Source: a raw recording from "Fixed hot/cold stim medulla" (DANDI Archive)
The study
The authors warm and cool water flowing past live larval zebrafish and ask how medulla neurons represent hot and cold. Optical planes were recorded one after another, each during its own run of the same roughly 18 min temperature sequence.

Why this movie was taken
It is one plane (index 11) of many from fish 85, 6 days post fertilisation, nac -/-; Elavl3-H2B:GCaMP6s, collected to sample hindbrain neurons. It was not chosen for what it shows and may be uneventful. One grey panel shows nuclear GCaMP6s: each small spot is a nucleus, brighter when its neuron is active. The field is aimed at the medulla but may include neighbouring regions. Frames average 15 raw frames (6.3 s), 171 in all, 0-1068 s; 0.893 µm per pixel. Approximate temperatures: 24.5 °C to 27 s; 18.2 at 77 s; 25.4 at 104 s; 23.9 at 135 s; 30.9 at 160 s; 28.6 at 194 s; about 34 at 214-224 s; 31.8 at 319 s; about 18 at 410-496 s; 25.1 at 542-622 s; about 32 at 658-729 s; 25.2 at 806 s; 24.1 at 867 s; about 17.7 at 922-970 s; 29 at 1006-1022 s; 25.2 at 1050 s; 30.3 at 1068 s. Smoothed, fixed contrast; no motion or bleaching correction, so focal drift is possible, and fast events are blurred. Orientation may be rotated or mirrored.

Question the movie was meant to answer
Does nuclear fluorescence in this plane change with water temperature, and if so where and when?

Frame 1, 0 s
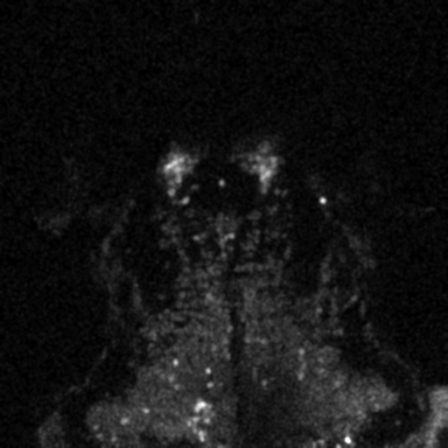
The system is the hindbrain of a 6-day-old zebrafish larva, where descending motor control and brainstem sensory processing share densely packed neurons on either side of a midline. The elavl3 promoter drives nuclear GCaMP6s in most neurons, so spikes that raise calcium brighten the nucleus; the nuclear sensor responds over seconds, and 6.3 s averaging blurs brief bursts further. In other larval work, trigeminal and other somatosensory neurons detect skin temperature and pass it to hindbrain cells, some tracking its level and others its rate of change, which then shape swimming. Flowing water will now cool and warm the fish repeatedly, testing whether neurons here follow hot, cold or the transitions.

At 0 s the water is near 24.5 °C, so this is baseline. Most neurons contribute a dim, fairly even signal on both sides of the dark midline, while a few isolated nuclei and a cluster beside the midline in the broad part of the brain are much brighter. Paired bright groups flank the midline at the narrow end, probably the caudal side, though orientation is uncertain. Their symmetry suggests a matched bilateral population, but one frame cannot separate ongoing firing from dense packing or strong sensor expression.

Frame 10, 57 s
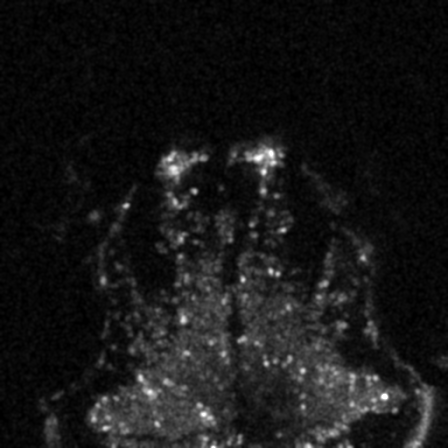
Cooling water appears to be recruiting a scattered set of hindbrain neurons on both sides of the midline. Activity is sparse at 13-25 s, with only isolated nuclei brightening in the lateral hindbrain, probably spontaneously. After cooling starts near 27 s, a pair of nuclei partway along the narrow part, faintly bright before, strengthens by 38 s. More nuclei join by 50 s, and at 57 s many spots brighten together, most densely in the broad lateral lobes, with others toward the narrow end.

Because neighbouring nuclei stay dim, selective calcium entry fits better than a uniform effect of cold on sensor brightness. Cold sensory input is a likely driver, but arousal or swimming could recruit the same cells, and this first cooling cannot separate them.

The imaged tissue shifted between 0 and 13 s, so the shrinking of the initially bright midline cluster may reflect a different plane; 13-25 s is the safer baseline.

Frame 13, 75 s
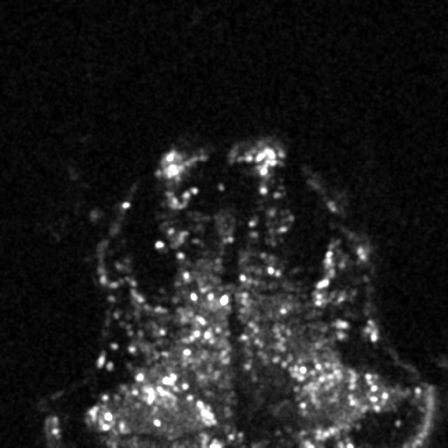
The hindbrain's response grows as the water nears its first cold trough of about 18 °C, and it does so mainly by recruiting more neurons. A nucleus beside the midline brightens at 63 s and climbs through 75 s, joined by others on its side. Between 69 and 75 s recruitment jumps: nuclei light up across the medial hindbrain, in both broad lateral lobes and along the lateral margins. This acceleration late in cooling would fit neurons with different cold thresholds, or slow build-up of nuclear calcium, but movement-related firing could add a burst.

The response is not uniform. A short row of nuclei medial to one lateral lobe fades after 63 s, and a medial nucleus bright through 69 s is dim by 75 s, so some neurons may fire only transiently. A slight focal shift could contribute, although a pair of landmark nuclei stays in place. Rewarming should help show whether these cells follow cold level or cooling rate.

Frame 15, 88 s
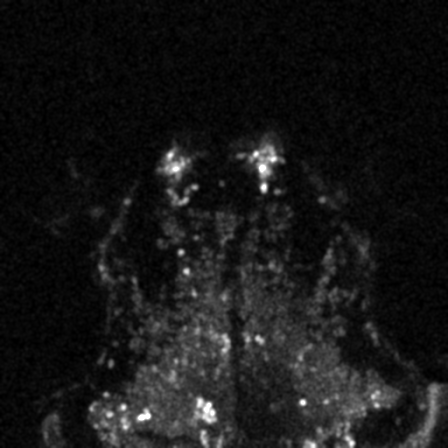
The hindbrain's cold-associated response collapses as the water rewarms from its trough near 77 s. Many medial and lobe neurons have already dimmed by 82 s, and by 88 s most nuclei have faded into the dim background. One neuron beside the midline stays strong through 82 s before dropping, so shutdown is staggered. Nuclear calcium clears over seconds, so firing probably eased around the trough or as warming began.

By interpolation the water is still only about 21 °C, below baseline. This favours neurons driven by falling temperature or by the coldest water over ones that track moderate cold, although the end of a swimming bout would look similar.

Some cells do not follow. Small groups on both sides of the midline and a cluster in one broad lobe stay bright, and a few lobe nuclei brighten, possibly with rewarming or slower decay. The caudal groups change outline, so a focal shift may account for some of the loss, though the landmark pair remains visible.

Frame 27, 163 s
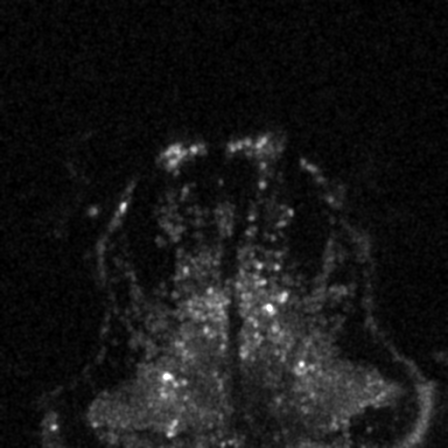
The medial hindbrain now mounts a strong, abrupt response to warming. After the water returned to baseline, the cold-associated activity ran down: the bright clusters left in one broad lobe and beside the midline had faded by 113 s. A few lateral nuclei in the opposite lobe were bright at 101-113 s and a few medial nuclei at 126 s, but 138-151 s was quiet.

Between 151 and 163 s, many nuclei on both sides of the midline light up, with others in the medial part of both lobes, while the lateral lobes stay mostly dim. The water was already about 28 °C at 151 s by interpolation, so recruitment came late in the ramp. That suits a heat threshold or slow integration better than simple tracking of warming rate, though a swim bout evoked by heat could do the same.

The caudal groups changed outline between 88 and 113 s, so focal drift may have exaggerated the earlier fading; they barely change from 151 to 163 s, making drift an unlikely cause of this burst.

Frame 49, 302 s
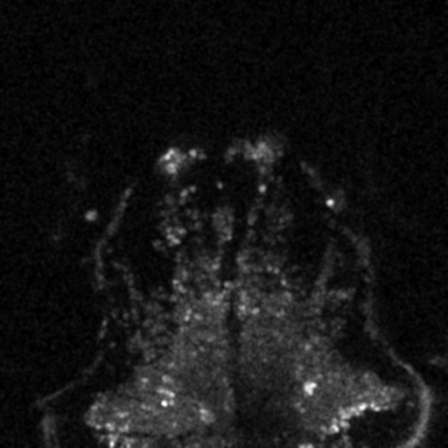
The medial hindbrain responds to heat in repeatable bursts, leaving only a weaker, slower signal while the water stays hot. The neurons recruited at 163 s have lost about three-quarters of their rise by 170 s, with the water still near 30 °C. Nuclear calcium can clear that fast (H2B-GCaMP6s decays over about 4 s [PMC8154985]), so firing probably stopped within seconds. Many of the same medial and lobe nuclei are bright again at 207 s, during the climb to about 34 °C, and most dim by 220 s. This repetition makes a chance swim bout less likely, though heat-evoked swimming remains possible.

The shutdown weakens the earlier idea of a simple heat threshold; sensitivity to warming, or rapid adaptation, fits most cells better. From about 245 s, however, scattered medial nuclei on both sides build up gently and stay moderately bright through 302 s, with the water probably still above 31 °C.

Other neurons behave differently. A cluster in one lateral lobe is brightest at 188 s, perhaps driven by slight cooling or movement. From 232 s the opposite lobe's margin brightens, followed by a cluster within that lobe, and both persist. Focal drift could contribute to their first appearance, but the margin keeps brightening to about 276 s in a plane that has settled, so some neurons probably do signal sustained heat.

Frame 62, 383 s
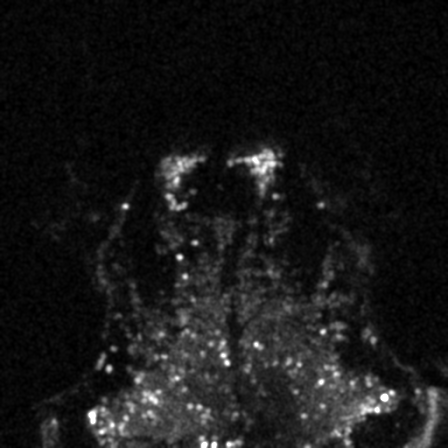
Cooling now recruits many neurons across both hindbrain lobes, well before the water becomes cold. Little changes through 327 s. At 339 s, a band of nuclei on both sides of the midline brightens and a few lobe nuclei join. The medial band fades by 358 s, while scattered lobe nuclei and the lobe margins take over, increasing through 383 s. A row of three nuclei on one side of the narrow part also strengthens from 358 s.

By interpolation, the water is only near 29 °C at 339 s and 26 °C at 358 s. This strengthens the case for neurons driven by falling temperature rather than a fixed cold threshold. The brief medial burst, in the region that answered warming, may instead reflect swimming or a response to change in either direction.

The bright lobe cluster that persisted through the heat disappears by 358 s, as expected of a warm-driven group. However, the caudal groups also change shape then, so focal drift could explain its loss; later recruitment within a steadier plane is more convincing.

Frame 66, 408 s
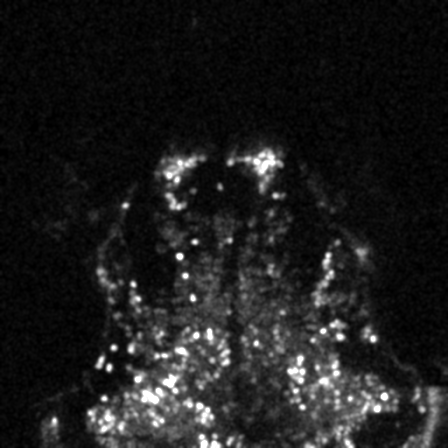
A second, larger wave of cold-associated activity now spreads through both hindbrain lobes as the water falls, by interpolation, from about 22 to 18 °C. A fourth nucleus joins the row in the narrow part at 390 s. By 396 s compact clusters are brightening in the medial part of both lobes, and through 402 and 408 s they strengthen while many neighbours join. A chain of nuclei along one side of the narrow part follows the same course.

This late surge resembles the first cooling, so it is probably temperature-driven. It tempers the preceding note: cells sensitive to falling temperature may respond early, while others need colder water or integrate cooling slowly. The steady build-up over about 18 s is less like a single swim bout. A paramedian nucleus weakens, so the response is not uniform. Two lateral landmark nuclei also dim, suggesting slight focal drift, but the row stays in place. The coming cold plateau should separate level from rate.

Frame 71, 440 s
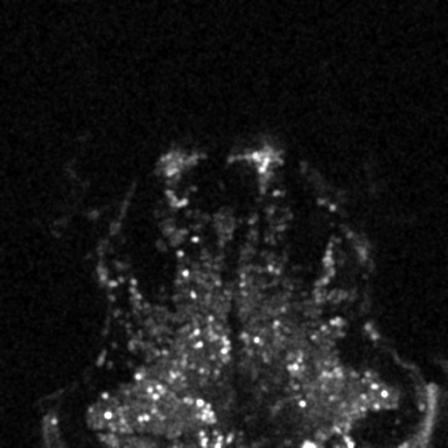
Most cold-recruited neurons are now winding down although the water remains near 18 °C, so this part of the hindbrain signals the onset of cold more strongly than its continuation. The dense lobe clusters stay bright at 415 s, then thin out through 421-433 s, and by 440 s only scattered nuclei stand out. This decline takes about 25 s, slower than the collapse during the first rewarming, so firing is probably adapting gradually here, whereas warming may actively cut it short. Loss of drive from falling temperature, followed by slow nuclear calcium clearance, could look similar.

A smaller group persists: three of the four nuclei in the narrow-part row, several paramedian nuclei and isolated lobe nuclei remain bright, while the row's formerly brightest nucleus weakens by 440 s. These are candidates for sustained cold coding. The caudal groups and lateral chain also soften and the tissue shifts slightly, so focal drift may exaggerate the fading.

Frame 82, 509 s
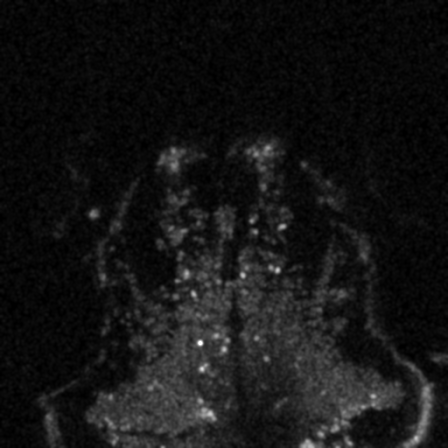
Most of the hindbrain's remaining cold-associated activity runs down while the water is still near 18 °C, and what is left fades as rewarming starts. The decline is broken at 458 s, when nuclei across the medial hindbrain and both lobes brighten together within one 6.3 s step and mostly fade over the next two. Temperature and tissue position are both steady then, so this burst needs another trigger, such as a swim bout or arousal. Afterwards both lobes keep scattered active nuclei, and a tight cluster in one lobe stays bright through 477-484 s. Almost all are dim by 496 s, when the temperature has barely moved, so adaptation fits this group better than warming-induced silencing.

A few neurons are better candidates for sustained cold coding. The strongest is a paramedian nucleus that was dim at 408 s, was already bright by 440 s and holds nearly constant brightness to 502 s; a neighbour builds up more slowly and peaks near 484 s. The first is still bright at 509 s, when interpolation puts the water near 20 °C, so it may still be cold-driven. Two nuclei of the narrow-part row and a pair across the midline also remain visible to 496 s, but at least one of the row nuclei has been fading throughout.

The row's other two nuclei fade by 465 s, weakening the earlier suggestion that three encode sustained cold, although focal drift could explain some losses and gains.

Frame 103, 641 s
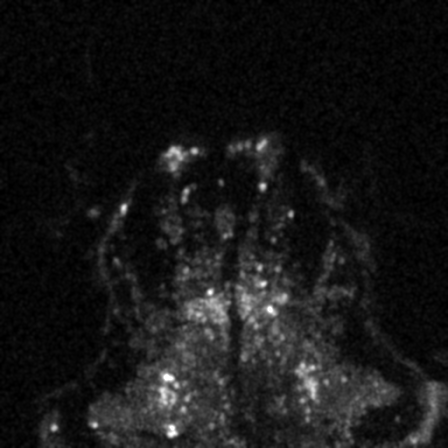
Warming above baseline again recruits the medial hindbrain, a third strong response to heating. After a quiet spell at 578-622 s with the water near 25 °C, a band of nuclei on both sides of the midline and a matched cluster in each lobe are faintly visible by 634 s and bright by 641 s, as the water goes, by interpolation, from about 27.5 to 29 °C. Many of these nuclei are the ones that answered warming at 163 and 207 s. The repetition after a steady baseline favours warming-driven input, although heat-evoked swimming could still recruit these cells.

Neither population strictly needs water above baseline. Nuclei at the lobe sites appear faintly at 528 s and brighten at 547-553 s, after rewarming from cold, and the medial band lights up faintly on both sides at 547 s, with the water only about 25 °C. Both fade by 578 s. They could therefore sense rising temperature across the range and respond more strongly when warming is faster or the water hotter.

The paramedian nucleus still lit at 509 s fades between 515 and 528 s as the water passes about 21-23 °C. Calcium clearance over about 4 s cannot by itself explain its late brightness, so loss of cold drive fits better than tonic firing. A lateral landmark dims and the caudal groups change at 641 s, suggesting a small shift of the tissue, but this seems unlikely to cause such a broad bilateral response.

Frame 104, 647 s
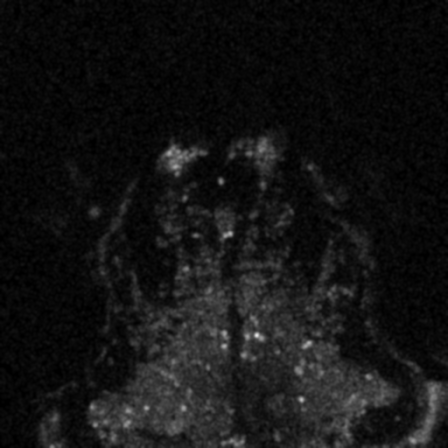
The imaged plane has probably shifted, so the sudden loss of the heat-associated pattern cannot be read simply as these neurons falling silent. Within one 6.3 s step, the dense medial groups and both lobe clusters lose about 95% of their rise while the water is still warming, by interpolation to about 30 °C. Nuclear GCaMP6s decays over about 4 s in other work [PMC8154985], and the 163 s burst kept about a quarter of its rise one step later, so this loss is somewhat too complete for clearance alone, although firing may well have stopped too. Several landmarks also disappear, the caudal groups change outline and a transverse band appears on one side, while the brain's outer margins hardly move between the two frames, pointing to a change in depth. The tissue has been sliding since 634 s, as it did on earlier warming ramps, so heating of the preparation is a likelier cause than a single swim, though movement could add to it.

Other nuclei are now bright on both sides of the midline and in the lobes. They may be warm-responsive neurons newly in view, but their earlier activity is unknown. The 641 s burst's duration therefore cannot be judged, and earlier fading that coincided with changed landmarks is weaker evidence for adaptation.

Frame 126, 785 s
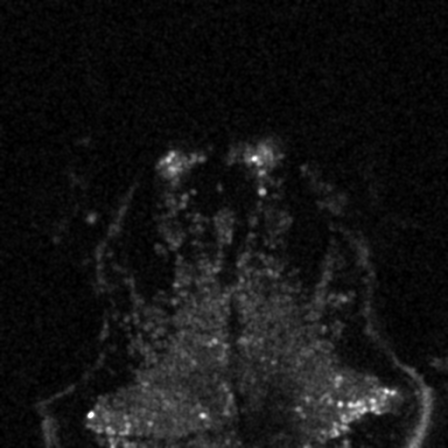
The medial hindbrain is still answering heat at 672 s, about 14 s after the water reached roughly 32 °C. More nuclei are bright on both sides of the midline than at 647 s, along with a few in the lobes, in a broadly similar plane. This supports the earlier suggestion that the loss at 647 s was not simply these circuits falling silent.

Most of this activity is gone by 678 s, on the stable hot plateau. Adaptation would fit, but the tissue also moves at this step, so a depth shift confounds the loss. A few nuclei flanking the midline remain visible, clearest at 716 s, and are candidates for sustained heat coding.

The lobe margins become active next. A marginal strip on one side is already bright at 691 s and strengthens slowly on the plateau, before any cooling. Once cooling starts, distinct nuclei brighten in both lobes from 741 to 760 s, and that side is densest by 785 s, with water, by interpolation, near 27 °C. Falling temperature is a likely driver, as in the previous slow cooling, because the water is still well above cold. The tissue slides by about 2 µm during this descent, so some of the marginal growth could be cells moving into view.

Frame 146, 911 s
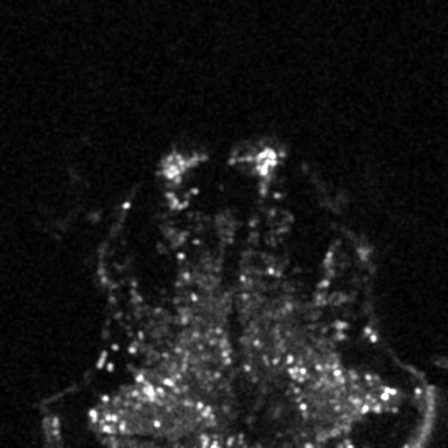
The hindbrain mounts its third strong response to cold after a quiet interval. The lobe-margin neurons recruited on the way down from heat are still active at 804 s, joined by a few medial nuclei, but most are dim by 829 s as the water settles near 25 °C. Only isolated nuclei flicker through 867 s, so very slow cooling barely drives this population.

When faster cooling resumes, lobe clusters and nuclei in the narrow part strengthen by 892 s (about 21 °C by interpolation). By 911 s (about 19 °C) neurons are bright throughout both lobes, beside the midline, along the lateral chain and in the caudal groups. Several narrow-part nuclei brighten in place, favouring activity over drift, although swimming could contribute.

The two descents have roughly similar average rates, yet the colder one recruits far more cells. This qualifies the 785 s reading: falling temperature matters, but so, probably, does absolute cold. Spots outside the brain also brighten, possibly peripheral sensory neurons, though their identity is uncertain.

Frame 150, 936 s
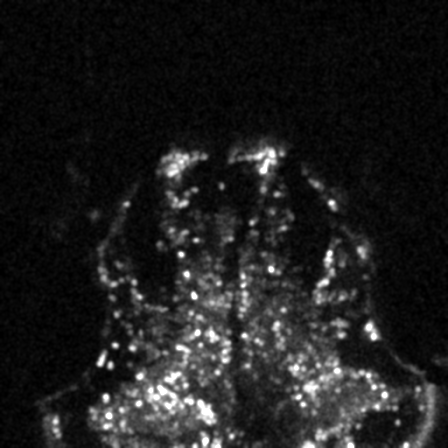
The cold response is still growing as the water levels off near 17.7 °C, and it is moving medially. Activity changes only modestly through 924 s, then between 924 and 936 s many nuclei brighten on both sides of the midline, including a row along one edge of it, while the medial parts of both lobes become denser. At the same time, several neurons at the lateral tips of the lobes dim, so recruitment is not uniform.

The first cooling also ended in a late medial surge, so these neurons probably need the coldest water or integrate cold slowly; a delay in nuclear calcium could carry the end of the ramp into the plateau. Medial cells also answered heating, so swimming or arousal common to both extremes remains possible.

The narrow-part row stays in place, supporting real activity, but new skin spots and altered outlines of one lobe and a caudal group suggest a slight focal shift that could explain some gains and lateral losses.

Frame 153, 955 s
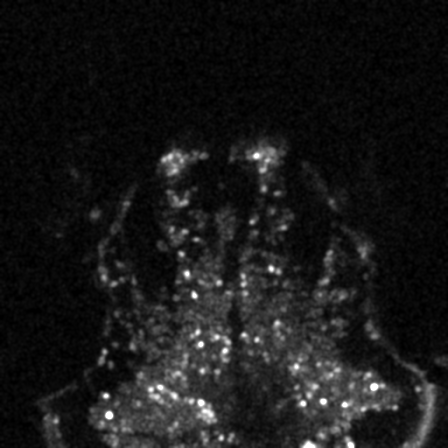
Most cold-recruited neurons wind down while the water stays near 17.7 °C, repeating the decline on the previous cold plateau and strengthening the view that most cells in this plane signal the onset of cold. The dense lobe clusters, lateral chain and midline-edge row dim progressively from 942 to 955 s, which fits reduced firing and slow calcium clearance from nuclei. The midline row's brief activity shows that the coldest water does not sustain it, so the late surge noted at 936 s could reflect delayed onset or movement.

A minority resists this decline. The paramedian nucleus that lasted through the previous plateau lights up again at 936-942 s and holds its brightness to 955 s, and its slower neighbour is still gaining. Their repeated late onset and persistence make them the strongest candidates for sustained cold coding, or for slow integration of cold. Two nuclei of the narrow-part row and the pair across the midline also stay visible, as before, though the row is already losing brightness. Several lobe nuclei strengthen too.

Spots outside the brain also fade, so sensory input might be adapting, but their identity is unknown; altered caudal groups suggest that slight focal drift contributes.

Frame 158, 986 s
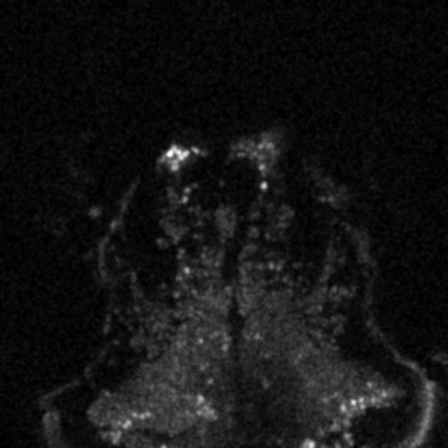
The remaining cold-associated activity shuts down as the water rewarms, and the timing strengthens the case for a small group that encodes sustained cold. The bright paramedian nucleus keeps its full level through 974 s, then falls at 980 s, when interpolation puts the water near 19-20 °C, and is almost gone by 992 s. Two nuclei of the narrow-part row and the pair across the midline, dimmer by now, follow the same course and are faint at 986 s, near 22 °C. The same cells faded with rewarming after the previous plateau, so loss of cold drive probably stops their firing and nuclear calcium then clears. Several bright lobe nuclei also last until rewarming, so the lobes are not purely onset-responsive.

At 974 s, as the temperature only just begins to turn, the midline-edge row and a patch in one lobe brighten briefly, perhaps a movement-linked event or a first response to rewarming.

The lobes' near-blank state at 986 s is less secure. Their margins now show a strip of bright nuclei, one caudal group brightens while the other softens, and the skin outline changes. These fit a depth shift, though warming could be recruiting marginal neurons. The decline at 980 s precedes most of this and is better evidence for reduced activity.

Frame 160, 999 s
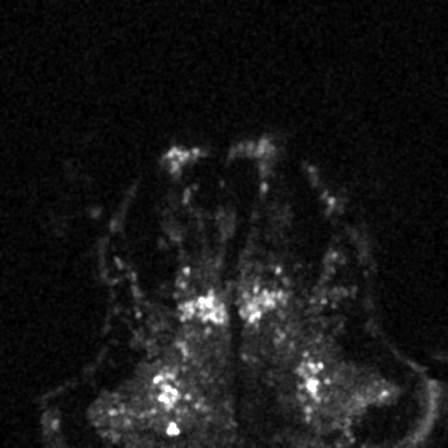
Rewarming has flipped the hindbrain from its cold-associated pattern to its warm-associated one: a band on both sides of the midline and the matched lobe clusters light up, a fourth strong response in these sites. All are faintly visible at 993 s, near 24-25 °C by interpolation, and intensely bright at 999 s, near 26-27 °C. Such a steep, bilaterally matched rise suggests shared warming-driven input, although a heat-evoked swim could also recruit both sides together.

Because this follows cold, and the water is still only mildly warm, a high heat threshold looks less likely; rapid warming probably matters, since this is the steepest ramp so far. Medial band and lobe clusters rise together, as they did faintly at 547 s after the slower rewarming, so neither population clearly leads.

At 999 s the marginal strip fades, a lateral chain appears and the caudal groups and skin change, indicating a depth shift that may exaggerate the jump. The individual nuclei match those of the earlier warm bursts only in part, which a different depth would explain. The faint onset at 993 s appears while the tissue is still sliding gradually and before this abrupt change, so it supports real activity.

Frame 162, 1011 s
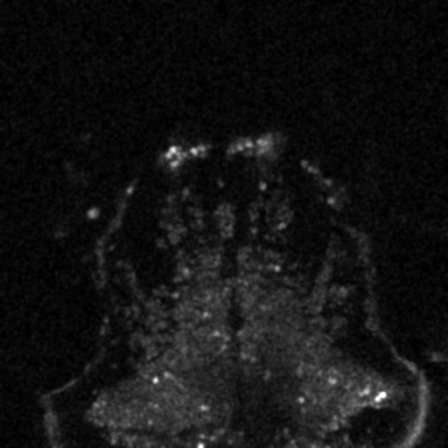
The medial warm-associated response disappears from view just as the warming ramp ends near 29 °C; firing has probably fallen sharply, but silencing alone does not easily explain so fast a loss. The dense groups flanking the midline and most of both lobe clusters, intensely bright at 999 s, are reduced to faint remnants by 1005 s, keeping only about 13% of their rise, and are nearly gone at 1011 s. With a nuclear GCaMP6s decay of about 4 s [PMC8154985], roughly a fifth or more should remain. Landmarks also change: the lateral chain fades by 1005 s, and by 1011 s the caudal groups and skin outline differ and new texture appears in the narrow part. As at 647 s, a depth shift probably removed some responding cells from view. The tissue has been displaced since rewarming began, as on every ramp, so thermal motion is a likely cause, with heat-evoked movement as an alternative.

A single lobe nucleus stays bright throughout, and neighbours at the opposite lobe's tip strengthen by 1011 s. They could carry a more sustained warm signal, but the changing plane makes this tentative.

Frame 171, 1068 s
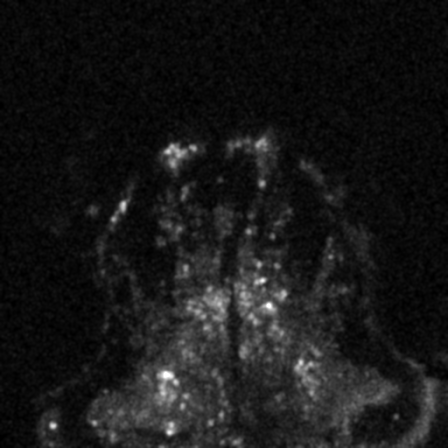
The medial hindbrain and matched lobe clusters answer warming with a fifth strong burst. Few neurons are active from 1011 to 1055 s as the hot plateau ends and the water cools to about 25 °C, and the band is still dark at 1061 s. By 1068 s, near 30 °C, dense nuclei on both sides of the midline and a cluster in each lobe are bright, and many are the same nuclei that lit at 163, 207 and 641 s. Repetition about 70 s after the last burst, following only mild cooling, suggests that the pathway recovers quickly and does not need a preceding cold period.

Cooling from 29 to 25 °C recruits little beyond a few nuclei near the midline and at the lobe tips. This suggests that falling temperature alone is a weak drive in this range, unless the responsive cells lay outside the plane.

At 1068 s the tissue has moved by about 4 µm in one step and the caudal groups, skin and narrow part change, so a depth shift may have helped bring these cells into view. Displacement alone is not enough, because similar offsets at 100, 157 and 534 s came with little or no medial activity, and the 163 s response arose in a steadier plane. The recording ends here, so this burst's duration is unknown.

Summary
Elavl3-positive hindbrain neurons receive temperature information, and calcium in their nuclei reports firing smoothed over several seconds. In this larva, cold and heat engage largely different neurons, even beside the midline. Cooling recruits scattered neurons across both lobes, then medially (57-75, 396-415 and 892-936 s). Most wind down during the two long cold plateaus; among nuclei recruited on both, the typical one keeps only about 17-31% of its onset signal. Most cells in this plane therefore signal the onset of cold. A few last until rewarming, and another plane of the same fish holds a lateral group that stays bright on both plateaus, so sustained cold coding exists in this hindbrain. Milder cooling from heat recruits fewer cells (339-383, 741-804 s).

Warming recruits dense nuclei on both sides of the midline and matched lobe clusters (163, 207, 641, 999 and 1068 s, faintly at 547 s). Where their ends can be seen, these bursts fade within about 6-12 s, often while the water is still hot or warming. This favours sensitivity to temperature change, with adaptation, over simple level tracking, although a weaker medial signal and one lobe margin build up slowly in sustained heat (245-320 s). Inputs and swimming were not recorded. A brief bilateral burst at 458 s, in steady cold and a still plane, shows that some bursts need no temperature change.

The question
Yes for the change itself, only partly for its cause. Cold-associated activity spans both lobes and is densest at 75, 408-415 and 936 s; warm-associated activity is concentrated beside the midline and in matched lobe clusters at 163, 207, 641, 999 and 1068 s. Selective, repeated recruitment argues against a uniform temperature effect on the sensor. The 163 s onset and the narrow-part nuclei brightening in place by 911 s are the best evidence for real activity.

The movie does not cleanly separate level, rate and movement. The tissue slides by up to about 4 µm, following the rate of temperature change after roughly 12 s, and does the same in three other planes of this fish, so the displacement is probably thermal rather than swimming. Similar offsets at 100, 157 and 534 s came with little or no medial activity, so displacement does not create the warm pattern, but it makes the losses at 647 and 1005-1011 s unreliable.

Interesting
1. The warm pattern returns in nearly the same medial nuclei at 163, 207, 641 and 1068 s, each time as a brief burst, and a partly overlapping burst occurs at 458 s without any temperature change. Medial neurons may take part in, or respond to, a stereotyped movement that heat makes more likely. Confidence is high for the repetition, low for the motor role. Volumetric imaging with tail recording, then paralysis with fictive motor recording, would test it.

2. A paramedian nucleus lights up only as the water reaches about 18 °C, holds nearly constant brightness through both cold plateaus (about 427-502 and 942-974 s) and fades with rewarming; a neighbour climbs more slowly. They could hold or integrate a cold signal. Two narrow-part nuclei and a pair across the midline also last, but at least one of the narrow-part cells declines. Confidence is moderate to high for the pattern, lower for the coding, because display saturation could hide a small decline. Registered single-cell traces during long holds at several temperatures, reached at different rates, would test it.

3. Spots outside the brain brighten in the cold (911-936 s) and fade by 955 s. Adapting peripheral sensory neurons could contribute to central adaptation. Confidence is low, because identity is unknown and planes shift. Sensory markers, with simultaneous ganglion and hindbrain imaging, would test it.

